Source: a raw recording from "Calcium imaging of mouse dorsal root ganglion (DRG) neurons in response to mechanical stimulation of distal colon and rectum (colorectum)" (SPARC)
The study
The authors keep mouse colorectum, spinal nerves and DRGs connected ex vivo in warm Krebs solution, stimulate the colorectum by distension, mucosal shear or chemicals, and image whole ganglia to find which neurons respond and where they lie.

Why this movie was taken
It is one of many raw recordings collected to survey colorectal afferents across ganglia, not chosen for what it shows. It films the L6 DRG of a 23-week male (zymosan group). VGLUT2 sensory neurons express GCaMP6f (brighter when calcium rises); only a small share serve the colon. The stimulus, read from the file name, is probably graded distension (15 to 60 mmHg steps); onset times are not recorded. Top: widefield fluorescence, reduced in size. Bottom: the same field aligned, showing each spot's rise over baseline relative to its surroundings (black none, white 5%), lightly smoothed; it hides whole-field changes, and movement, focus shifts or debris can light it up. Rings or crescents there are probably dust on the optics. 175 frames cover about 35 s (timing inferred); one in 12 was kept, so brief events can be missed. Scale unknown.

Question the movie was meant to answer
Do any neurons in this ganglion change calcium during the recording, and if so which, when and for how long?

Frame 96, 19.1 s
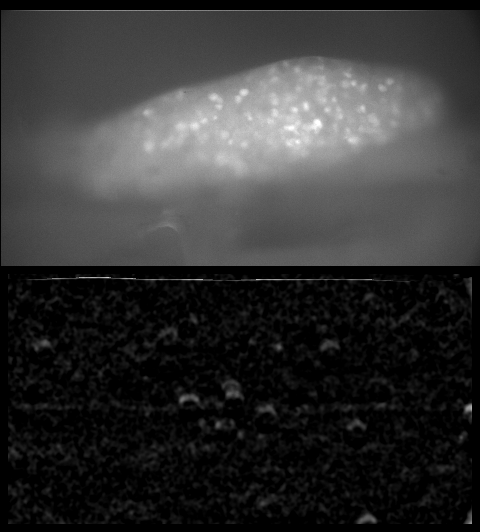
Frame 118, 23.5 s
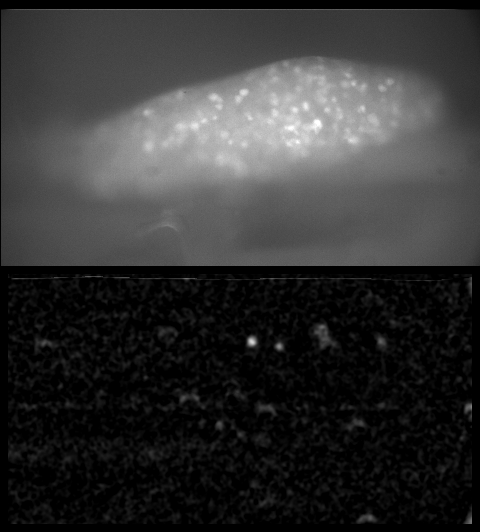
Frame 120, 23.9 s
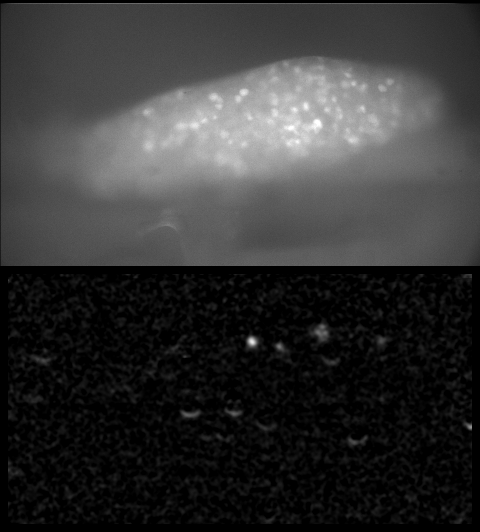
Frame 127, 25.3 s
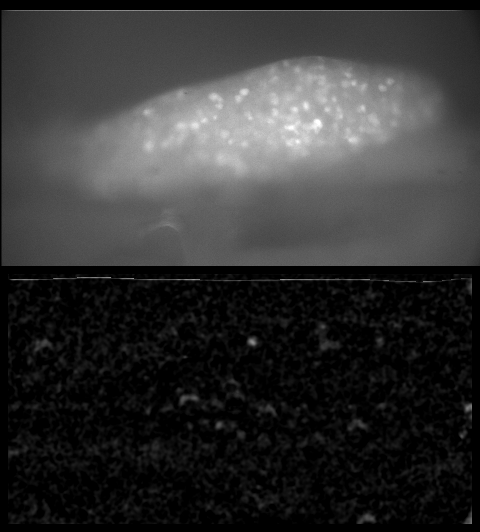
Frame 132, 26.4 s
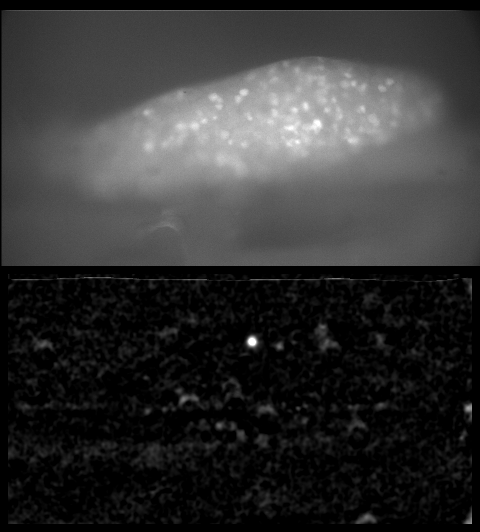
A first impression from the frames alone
One neuron switches from isolated small transients to sustained calcium plateaus from the third pull onward. Seen: this soma makes brief rises of about 2 to 2.5% near 0.4, 6.4 and 13.9 s, then holds about 5% through the third displacement and 9 to 10% for over 4 s in the fourth. Established: GCaMP6f fades in 1 to 2 s in these somata, so the plateaus need continuing spikes, and calcium left over at 25.1 s (about 2.5%) cannot explain a level still high at 30 s. Inference: this could be a threshold crossing as pressure rises, or sensitisation by the earlier steps. The notes' summary says the other distension recording has the opposite order (large, smaller, then silent), which argues against a fixed pressure threshold and suggests a changing bowel or nerve-ending state. The three small rises are about 6.0 and 7.5 s apart, the first with no pull on the tissue, so even the two within the early pulls may be ongoing firing rather than responses.

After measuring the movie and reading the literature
One gut nerve cell's pressure response reverses once
One mouse gut-sensing nerve cell showed only small blips during two mild stretches of the bowel and long calcium rises during two stronger ones, but in one of two further stretch recordings it did the reverse, so one series of stretches did not fix its threshold; the cause is untested.

The cause of this cell's behaviour is untested: pressure, bowel contraction and rest times were not recorded, and the one proxy I could run, ganglion displacement, correlated inconsistently with its signal. What is seen concerns one cell in one zymosan-group mouse.

On the upper border of this L6 ganglion a spot gives three brief rises of 2.2-2.6%, then about 5% through the third pull and 9.4-10% through the fourth. All come from one place within about a pixel. The plateaus exceed every one of 600 random ganglion points; the 6.6 s rise does not exceed the null maximum. At equal displacement the spot reads 0.56% early and 4.6-5.4% later, which argues against movement or focus. Three measuring sizes agree. No distinct soma is visible at rest, so two stacked cells remain possible.

Small rises decay with a time constant near 1 s, in line with the 1.31 s single-spike transient of the source paper. A flat level for over 4 s therefore probably needs continuing spikes. That part of the first reading is supported.

Alone, the movie fits the published high-threshold muscular class. In the second distension recording the order is reversed: 7.2, 3.4, 0.3 and -0.1%. In the third, at another focus, it is irregular. The original order thus repeats in none of two further trials, with one clear reversal. A fixed threshold is unlikely, though delivered pressure is only inferred and displacement in the second recording barely rises after step 2.

Among 40 candidate maxima, many of them movement or dust, only this spot reversed clearly, with one faint companion. Another spot, (366,107), changed in the opposite direction, and the neighbour at (280,79), steady in both Lyr1 distension trials, responded only to step 1 in Lyr2_2d. These results weaken a single shared bowel state. The companion's correlation also falls to its null limit in the third trial.

Dependence on local wall state remains my leading inference, because muscular afferents respond to contraction and the cell shows a delayed burst and later transients in Lyr2 shear, the later ones during slow drift. Sensitisation followed by desensitisation is a serious rival. Whether the early rises are weak responses or ongoing firing cannot be decided.

The nearest paper I opened, PMC6513768, classifies L6 cells by one graded series; no repeated series of one cell appeared in the part read. What is left as new is one reversal. Recorded pressure, randomised steps and a smooth-muscle relaxant would test the cause.

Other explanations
1. Fixed pressure threshold (published HT-muscular class). For: 1d alone fits recruitment at the two highest steps. Against: in 2d the largest response is at step 1 and steps 3-4 are silent. Caveat: delivered pressure is unrecorded and 2d displacement barely rises after step 2. About 10%.

2. History: sensitisation during 1d, then desensitisation, adaptation or spike failure in 2d. For: 1d precedes 2d by file name; plateaus grow; slow decay after pull 4. Against: Lyr2_2d has brief peaks in every step; Lyr2 shear has late transients. Rest intervals unknown. About 25%.

3. Ongoing bursting unrelated to stimulus. For: the first rise of 1d has no pull; late shear transients. Against: four large rises begin 0.4-0.6 s after pull onset (1d pulls 3-4, 2d pulls 1-2). About 12% alone. Whether the 6.6 and 13.6 s rises (about 1.0 and 1.4 s after onset) are responses or ongoing firing cannot be decided.

4. Two overlapping cells, focus or motion. Against: common centre, matched-displacement test, three ROI sizes. Two stacked cells active in different movies cannot be fully excluded. About 8%.

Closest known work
Nearest: PMC6513768 (opened, Methods to early Discussion): same laboratory and preparation, graded distension, HT-muscular 18.2% of L6 cells. Same: cells recruited only at higher steps. Left as new: one cell whose step order reversed between two series; no repeat trials seen in the part read.

PMC7991386 (opened, passages): source paper, same class scheme, no reversal found.

PMC6288476 (opened, passages): muscular afferents respond to contraction; possible mechanism, no imaged reversal.

PMC5117853 (opened, passages): skin afferents in L6, responses stable over repeats in 32 cells; different organ and indicator.

PMC12401814, PMC4676135, PMC4226564, PMC7954293: search results only, not opened.

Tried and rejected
Unbiased search in 1d and 2d: 40 local maxima above 1.2%, 8 of them near dust. Most change gradually with displacement in both movies and look like movement, so 40 is not a count of responding neurons. 1 of 40 reversed clearly (252,75); a weak one at (317,65), part of the faint (322,64) spot, also reversed. (280,79) kept its order and (366,107) appeared only late in 2d.

Against a 'stable neighbour': (280,79) is stable in 1d and 2d only. In Lyr2_2d it responds in step 1 alone (1.3, -0.3, -1.0, -0.9%) and is silent in Lyr2 shear, although it responds in Lyr1 shear; local sharpness there is similar (11.0-11.1 vs 10.9-11.8), so focus is not clearly the reason.

(380,73) joins in pull 3 of 1d but does not follow in 2d.

Processing: the display panel is smoothed, clipped at 5% and hides whole-field change; the result stands in raw ratios with three ROI sizes. Keeping 1 frame in 12 can hide single spikes and blur onsets by 0.2 s, and could make spaced transients look isolated, but cannot create 4 s plateaus or reverse step order. Widefield projection could merge two stacked cells.

Residual calcium, chance fluctuation and motion rejected for the plateaus. Lyr1 shear is not a usable negative (noise 0.86%, nearly 40 px movement).

